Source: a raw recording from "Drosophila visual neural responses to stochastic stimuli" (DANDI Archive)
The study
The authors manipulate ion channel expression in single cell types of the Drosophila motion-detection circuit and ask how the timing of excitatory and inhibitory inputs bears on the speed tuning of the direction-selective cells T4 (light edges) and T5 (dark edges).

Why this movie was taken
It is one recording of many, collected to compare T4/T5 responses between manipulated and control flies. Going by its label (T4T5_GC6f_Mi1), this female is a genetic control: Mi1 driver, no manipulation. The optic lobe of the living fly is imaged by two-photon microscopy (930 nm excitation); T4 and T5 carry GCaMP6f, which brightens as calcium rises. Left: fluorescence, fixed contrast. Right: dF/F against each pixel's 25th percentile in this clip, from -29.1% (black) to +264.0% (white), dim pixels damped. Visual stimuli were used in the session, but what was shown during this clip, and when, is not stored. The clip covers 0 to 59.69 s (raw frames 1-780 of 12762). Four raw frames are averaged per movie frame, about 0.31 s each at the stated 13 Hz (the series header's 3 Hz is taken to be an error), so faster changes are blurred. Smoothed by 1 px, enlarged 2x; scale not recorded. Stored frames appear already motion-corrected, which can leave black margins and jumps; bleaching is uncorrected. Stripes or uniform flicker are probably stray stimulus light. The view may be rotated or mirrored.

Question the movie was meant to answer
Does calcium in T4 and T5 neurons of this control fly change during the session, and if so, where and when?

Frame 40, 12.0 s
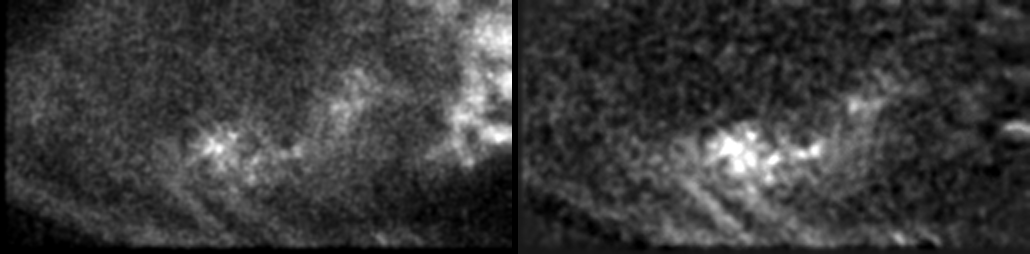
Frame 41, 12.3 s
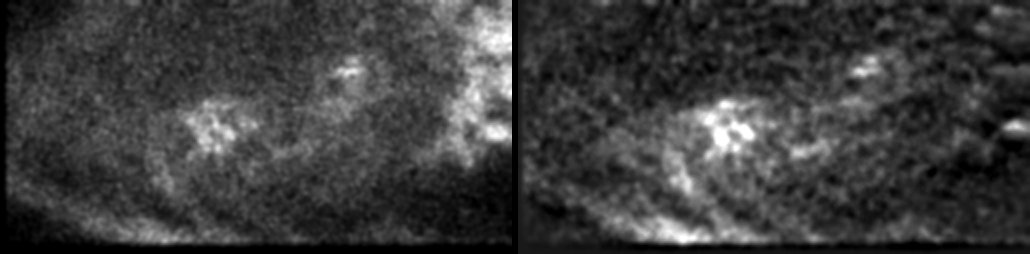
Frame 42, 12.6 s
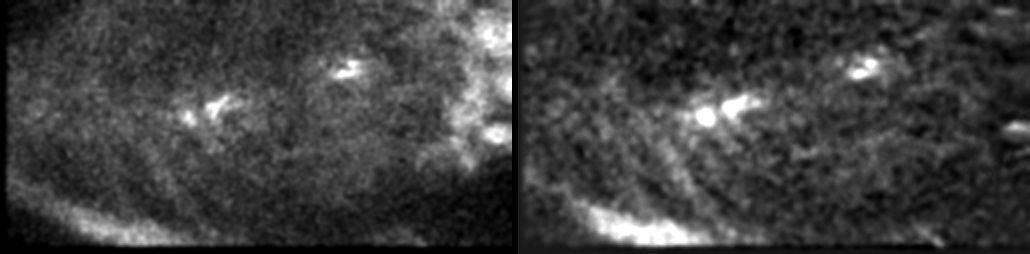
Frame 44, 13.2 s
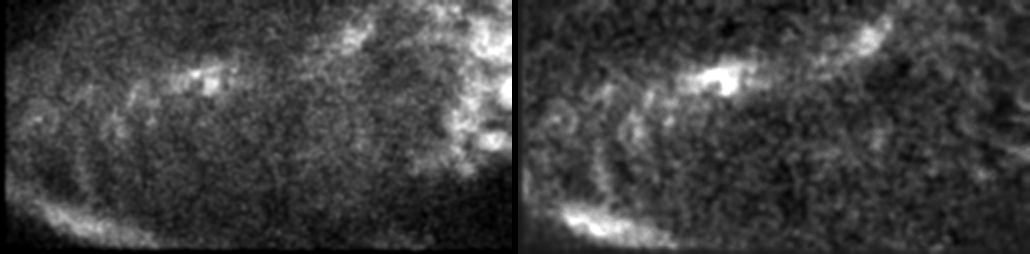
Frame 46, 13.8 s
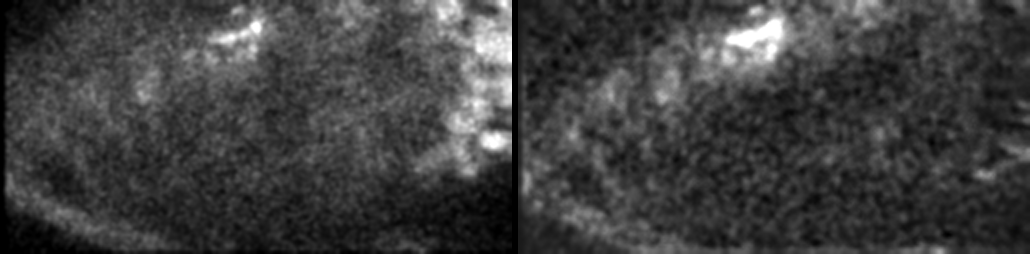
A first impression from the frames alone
Opposite sweeps use separate tracks: the active core lies farther from the bright clumps in one direction and nearer in the other, whatever the edge polarity. The notes call responses one and three the same path in reverse and say layers cannot be resolved. The fixed close-up box suggests otherwise. At a similar distance from the margin, the T4/T5 core lies in the half away from the clumps in responses one (12.6 s) and two (25.2 s), but in the half toward the clumps in responses three (33.8-34.2 s) and four (45.8-46.2 s). The offset follows sweep direction, not the inferred bright/dark polarity, and runs mostly across the travel, so GCaMP6f lag along the path would not readily give it. The tracks converge near the margin. From other work, T4 and T5 with the same preferred direction share a lobula plate layer and opposite directions end in neighbouring layers. Inference: the movie may resolve two such layers, each shared by the ON and OFF pathways. A few single-frame cores, by eye, support this.

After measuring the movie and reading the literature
Opposite motion directions light different strips of brain
In a fly's motion-vision centre, edges moving in opposite directions light up different neighbouring strips, and in this fly light and dark edges moving the same way share their main strip, as expected from the known direction-sorted layers of this brain region.

What could not be tested comes first: this clip holds one sweep per condition, with no stimulus log, layer marker or scale, so layer identity and edge polarity are inferred.

T4 and T5 cells report light and dark moving edges. Each subtype sends its terminals to one of four lobula plate layers by preferred direction, and T4 and T5 of one direction share a layer (PMC5582866). The first reader suggested that this movie shows such sorting.

Two sweeps run up the picture (R1, R2) and two down (R3, R4). In per-pixel peak maps, indifferent to indicator lag, the mid-neuropil core (y 75-105) lies at x=211 and 188 for the upward sweeps but 251 and 268 for the downward ones. The order holds in 5 of 6 height bands for R1/R3 and 4 of 6 for R2/R4, failing only near the lower margin. Same-direction maps match best in 300 of 300 neuropil boxes, with or without registration and in the supplied dF/F panel. Tissue shift is at most 5 pixels sideways. Frame averaging blurs along the travel, not across it.

The correction is that there are more than two tracks. The upward light sweep also lights a strip near the clumps, at x about 346, and the downward one has a second peak or shoulder at about 305-320. If the clumps are posterior cell bodies, the order up, down, down, up would match layers 1 to 4 driven by an oblique edge.

Polarity is inferred from background light that steps up, down, up, down at R1-R4 in four other flies and, in this movie, from which side areas light up with R1/R3 and R2/R4.

Among five other movies, light edges repeat the separation in two: 7 of 7 bands in the slowpoke-RNAi fly and 5 of 5 in another control. Dark edges repeat it cleanly in none: 4 of 7 bands in the first, at noise in the second. Three movies could not test it. So 'whatever the polarity' rests on this fly alone. Also against it, whole-field correlations do not separate direction from polarity, and the second control's box correlations are weak or reversed.

This is known biology. Direction maps in sublayers and two-region responses to diagonal motion are published for these terminals (PMC5047565), as are maps with ON and OFF edges (PMC8769539). The source paper could not be read; its abstract mentions no such map. Nothing new is established.

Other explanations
Image shift (under 3%): clump x shift at most 5 px against 40-60 px, and the result is the same with no registration at all.
GCaMP6f lag along the path (under 3%): peak maps ignore time and the offset is across the travel.
Making of the movie (under 3%): four-frame averaging blurs along the travel, not across it; smoothing is 1 px; the supplied dF/F panel and my own dF/F from the intensity panel agree; the excerpt leaves one sweep per condition, so repeatability within the fly is untested.
Edges crossing different parts of the visual field (about 7%): no stimulus record excludes it, but the strips run parallel over the same span of travel, interleave up, down, down, up, and recur in other flies for light edges.
Polarity rather than direction (about 3% in the main movie): same-polarity maps correlate near 0.06. In the slo-RNAi fly, though, dark edges weight the strips differently: R4's brightest strip is at +174 and R3's at +64 (R4 also peaks at +50), and R2's main peak is the near-clump strip in 3 of 7 bands.

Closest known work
Nearest: PMC5047565 (passages read): T4/T5 terminals imaged with GCaMP5 in the lobula plate; four grating directions activate specific sublayers, and diagonal motion activates regions overlapping those of two cardinal directions. Same: direction-sorted strips, and double strips for oblique motion. Differs: gratings, ON and OFF not separated.
PMC5582866 (passages read): states that T4 (ON) and T5 (OFF) project by preferred direction into one of four layers, 1 most frontal to 4 most posterior, citing Maisak et al. 2013 (not opened; no open copy found). Same: the sorting and ON/OFF sharing. Differs: this movie has no layer label.
PMC8769539 (passages read): GCaMP6f in T4/T5 terminals, ON and OFF edges in eight directions, layers A-D, with layer A and B cells mostly tuned to diagonals. Same: method and layout. Differs: a quantified multi-fly map.
PMC13211874 (passages read): ROIs grouped by ON/OFF and by layer A-D from moving edges.
Left as new: nothing established.

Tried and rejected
Phase correlation on the clump region: missed synthetic 6 px x shifts; replaced by template matching, which passed the same test.
Against my reading: whole-field map correlations do not separate direction from polarity (main movie 0.45/0.35 against 0.42/0.39; rec_15983382 R2R4 0.74 and rec_15983195 R2R4 0.46 exceed their same-direction values). I set them aside because these boxes include dendritic areas and brightness artefacts, but that choice was made after seeing them.
Against: in a neuropil box of rec_15983382 R2R4 0.42 and R2R3 0.46 exceed R1R2 0.17 and R3R4 0.17; with random boxes same direction wins 279 of 300 but only by 0.20 against 0.13 and 0.16.
Against: dark edges in rec_15983218 keep the order in only 4 of 7 bands; its R3R4 correlation is 0.10, although same direction still wins 300 of 300 boxes on average (0.25 against -0.05 and -0.22).
Against: the lowest bands of the main movie do not keep the order.
Profile-shift fits that hit the search limit in the other movies were not used.

